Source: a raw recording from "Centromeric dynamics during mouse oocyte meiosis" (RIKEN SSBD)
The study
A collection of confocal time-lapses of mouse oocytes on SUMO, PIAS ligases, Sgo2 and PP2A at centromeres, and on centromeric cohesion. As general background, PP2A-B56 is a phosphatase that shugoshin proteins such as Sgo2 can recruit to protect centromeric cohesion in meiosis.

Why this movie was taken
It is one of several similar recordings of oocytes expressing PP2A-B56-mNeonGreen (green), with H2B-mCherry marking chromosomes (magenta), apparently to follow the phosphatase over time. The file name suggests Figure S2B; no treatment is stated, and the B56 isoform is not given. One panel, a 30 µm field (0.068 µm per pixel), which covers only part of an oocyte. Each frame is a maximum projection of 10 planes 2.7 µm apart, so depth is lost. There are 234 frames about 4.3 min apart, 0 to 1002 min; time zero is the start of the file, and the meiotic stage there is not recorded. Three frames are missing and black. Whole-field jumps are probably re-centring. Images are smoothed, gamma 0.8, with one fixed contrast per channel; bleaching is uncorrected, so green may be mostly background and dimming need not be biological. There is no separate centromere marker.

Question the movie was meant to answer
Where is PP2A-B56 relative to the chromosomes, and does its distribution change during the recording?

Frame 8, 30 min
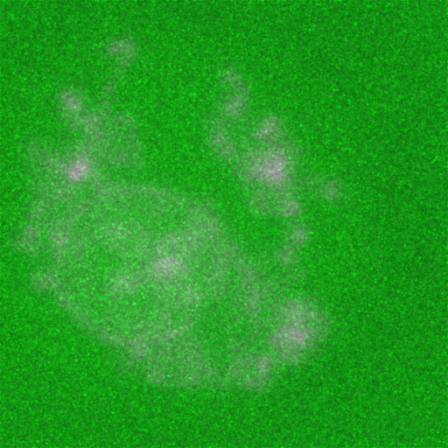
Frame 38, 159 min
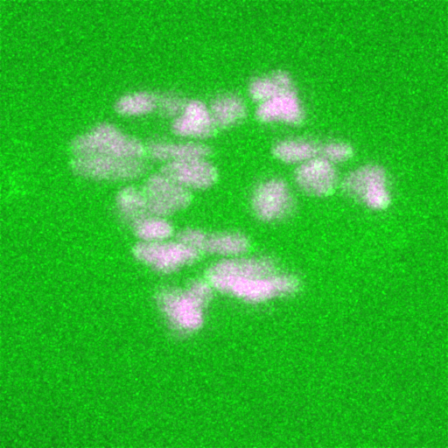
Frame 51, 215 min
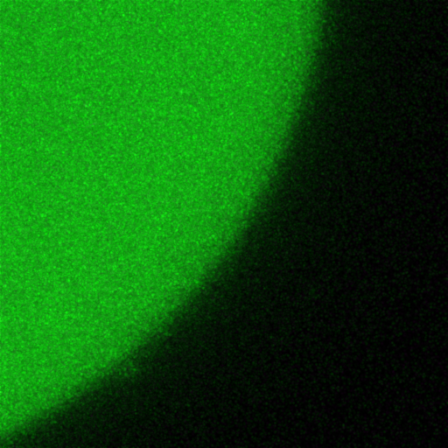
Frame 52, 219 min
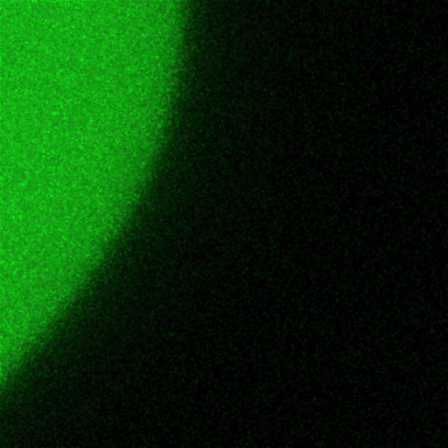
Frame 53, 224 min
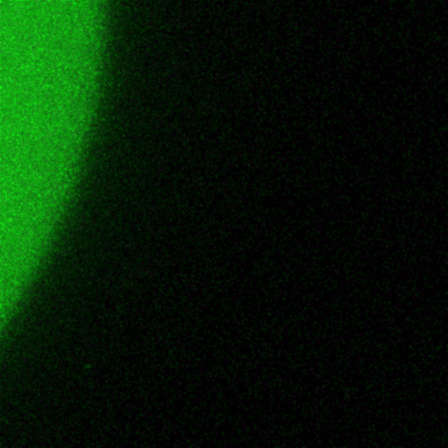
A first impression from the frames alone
PP2A-B56 patches at probable spindle poles, resolving into an arc of small puncta. Seen: a faint patch without chromatin lies beyond one end of the chromosomes at 142 min, another lies beyond the opposite end at 159-168 min, and at 198 min the latter is a speckled arc several micrometres long facing the bivalents. The background describes PP2A-B56 at centromeres, not at poles. Established: mouse oocyte poles form from many acentriolar MTOCs. Inference: the puncta match MTOCs gathering into a pole, so a B56 pool might oppose Plk1 or Aurora A there. The recorded cohesion role would not explain this pool.

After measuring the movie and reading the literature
Phosphatase B56 patches at probable egg spindle poles
In 4 of 4 mouse oocytes, a fluorescent form of the phosphatase subunit B56 forms patches, away from the chromosomes, at the two ends where spindle poles would be expected in the first meiotic division, but no pole marker was imaged to prove that they are poles.

What cannot be tested comes first: these movies carry no marker for microtubules or microtubule-organising centres (MTOCs) and no unfused mNeonGreen control. Pole identity is therefore an inference.

Mouse oocytes have no centrosomes in meiosis I; they break up and regather MTOCs into two poles (PMC4501430). The first reader proposed that faint PP2A-B56 patches beyond the bivalents are these poles.

The patches are real. In the main movie a detector found 32 chromatin-free peaks and none in the inverted image, mostly 8-18% above cytoplasm. In aligned frames 16 of 17 peaks lie on the bivalent axis, where available area predicts 28%. The other oocytes give 195/217, 125/131 and 161/179 against 38-47%. So 4 of 4 oocytes show them, although peaks in successive frames are not independent. The late arc is granular beyond noise, but separate puncta are not established.

In 3 of 4 oocytes foci or patches appear before bivalents clearly align; the fourth, L12, is ambiguous because its cytoplasm is clipped to black. From peak to late meiosis I, amplitude falls in 3 of 3 oocytes that could be followed (8.3 to 3.7, 12.3 to 6.1, 12.4 to 7.4), but patches persist to the last frames before anaphase, and the larger percent decline partly reflects rising cytoplasm. In meiosis II the axis signal is close to the off-axis level in 3 of 3, though weak peaks remain, most often in L14 (48/110 frames). Strong patches would have been found there; weak ones might be missed.

Could processing produce this? Maximum projection cannot create an on-axis patch, but it can superimpose patches at different depths, shorten distances and make a bowl-shaped pole look like an arc; it also raises background. Fixed contrast and gamma make L6 percent excess small and clip cytoplasm in L12, L14 and L3. Spatial smoothing correlates noise into grains, so the puncta claim is the weakest.

B56 on MTOC or pole material is the best explanation (about 75%). Kinetochore-derived B56 carried poleward, general pole accumulation, and autofluorescence remain rivals. Opposition to Plk1 or Aurora A is untested.

The nearest paper opened reports B56gamma at oocyte poles in C. elegans (PMC7787666). What remains is the mouse case and its time course; passages read from mouse reviews mention only centromere and kinetochore pools. The probable source paper (Ding et al. 2018) was unavailable and may show it in Figure S2B. I call this a new case of a known kind. Co-imaging Cep192 with B56, an mNeonGreen-only control and endogenous staining would settle it.

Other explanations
(1) Kinetochore-derived BubR1-B56 carried poleward by dynein, about 12%. For: BubR1 localises B56, and checkpoint proteins are stripped to poles (PMC7072534). Against: foci precede clear alignment in 3/4 oocytes and weaken later in MI in 3/3. Not excluded, above all for later arcs.
(2) A general pole-region accumulation that any overexpressed fluorescent protein might show, about 7%. Against: compact early foci. Needs an mNeonGreen-only control.
(3) Autofluorescent or aggregated vesicles gathered at poles, about 5%. Against: on-axis in 4/4, arc shape, much weaker in MII in 3/3. Needs the same control.
(4) Noise, display scaling or H2B bleed-through, about 1%. Against: 0 inverted peaks in L6 and flat H2B at most L6 patches. Red z is somewhat higher in the others (medians 1.4-1.9), so a small chromatin-halo contribution there is not excluded.

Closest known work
NEAREST: PMC7787666 (opened; C. elegans oocytes). GFP-tagged B56gamma (PPTR-2) is at midbivalents, kinetochores AND spindle poles in meiosis I, then central spindle; scaffold PAA-1 is at poles even after PPTR-1/2 depletion. Same: B56 at acentriolar oocyte poles. Left as new: mouse, foci before bivalent alignment, weakening through MI and little or none in MII.
PMC4501430 (opened): mouse MTOCs fragment around NEBD and refocus into two poles. Similar sequence; no PP2A in passages returned.
PMC7072534 (opened): mouse oocyte PP2A-B56 review; passages read give centromere/kinetochore pools, no pole pool.
PMC12357305 (opened): review; centromere (Sgo2) and kinetochore (BubR1) pools, KIF4A at central spindle.
PMC8967304 (opened): PP2A-A at mouse MII kinetochores; no pole signal in passages read.
PMC5432312 (opened): mouse B55alpha, no specific accumulation after GVBD; different subunit.
PMC12669969 (opened): Drosophila oocytes, a PP2A-B56 docking motif supports spindle binding of Mei-38/TPX2; not pole localisation.
Opened, nothing on B56 at poles in passages returned: PMC8013787, PMC12436617, PMC12214816, PMC7617652 (no match), PMC13174702 (only a citation).
Drosophila 'Multiple pools of PP2A' (PMC8325958): not available.

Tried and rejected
REJECTED: gain-boosted green was saturated, replaced by band-pass. Tracking of single puncta was not attempted: 4.3 min sampling and low contrast. My first statement that patches fade before chromosomes separate was too strong: they persist in the last MI frames.

MEASUREMENTS AGAINST: (a) the fall in percent excess is partly a rise in cytoplasm, e.g. L3 cytoplasm 2.4 to 6.2; the ratio falls 5.2 to 1.1 but amplitude only 12.4 to 7.4. (b) L3's amplitude is not monotonic (8.1 then 11.0). L6 shows no decline before it leaves (25.7, then 21.3). (c) MII is not empty: 14/93, 7/109, 0/107 frames had a peak in a check/108 in a check (on-axis 9, 32, 6). L14's are weak (median amplitude 1.7 against 6-12 in MI) but count against 'absent'. (d) Inverted peaks occur in L12 (28), L14 (5), L3 (8) in aligned frames. (e) In unaligned frames 8/12, 16/16, 15/28, 20/20 had peaks, but inverted-peak frames were 0, 9, 0, 3. (f) Off-axis maximum in L3 frames 74-83 is high (7.4). (g) L6 frames 21-24 and 29 contain off-axis or chromatin-adjacent peaks.
SENSITIVITY: synthetic patches of amplitude 12 were recovered in 97-100% of sampled MII frames; amplitude 8 in 56-91%, amplitude 5 in 6-27%. Weak MII patches could be missed.
SEPARATE: much brighter anaphase I midzone/midbody signal, 92-162 linear units against about 12-26 for non-chromatin maxima in MI, in 3/3 oocytes.

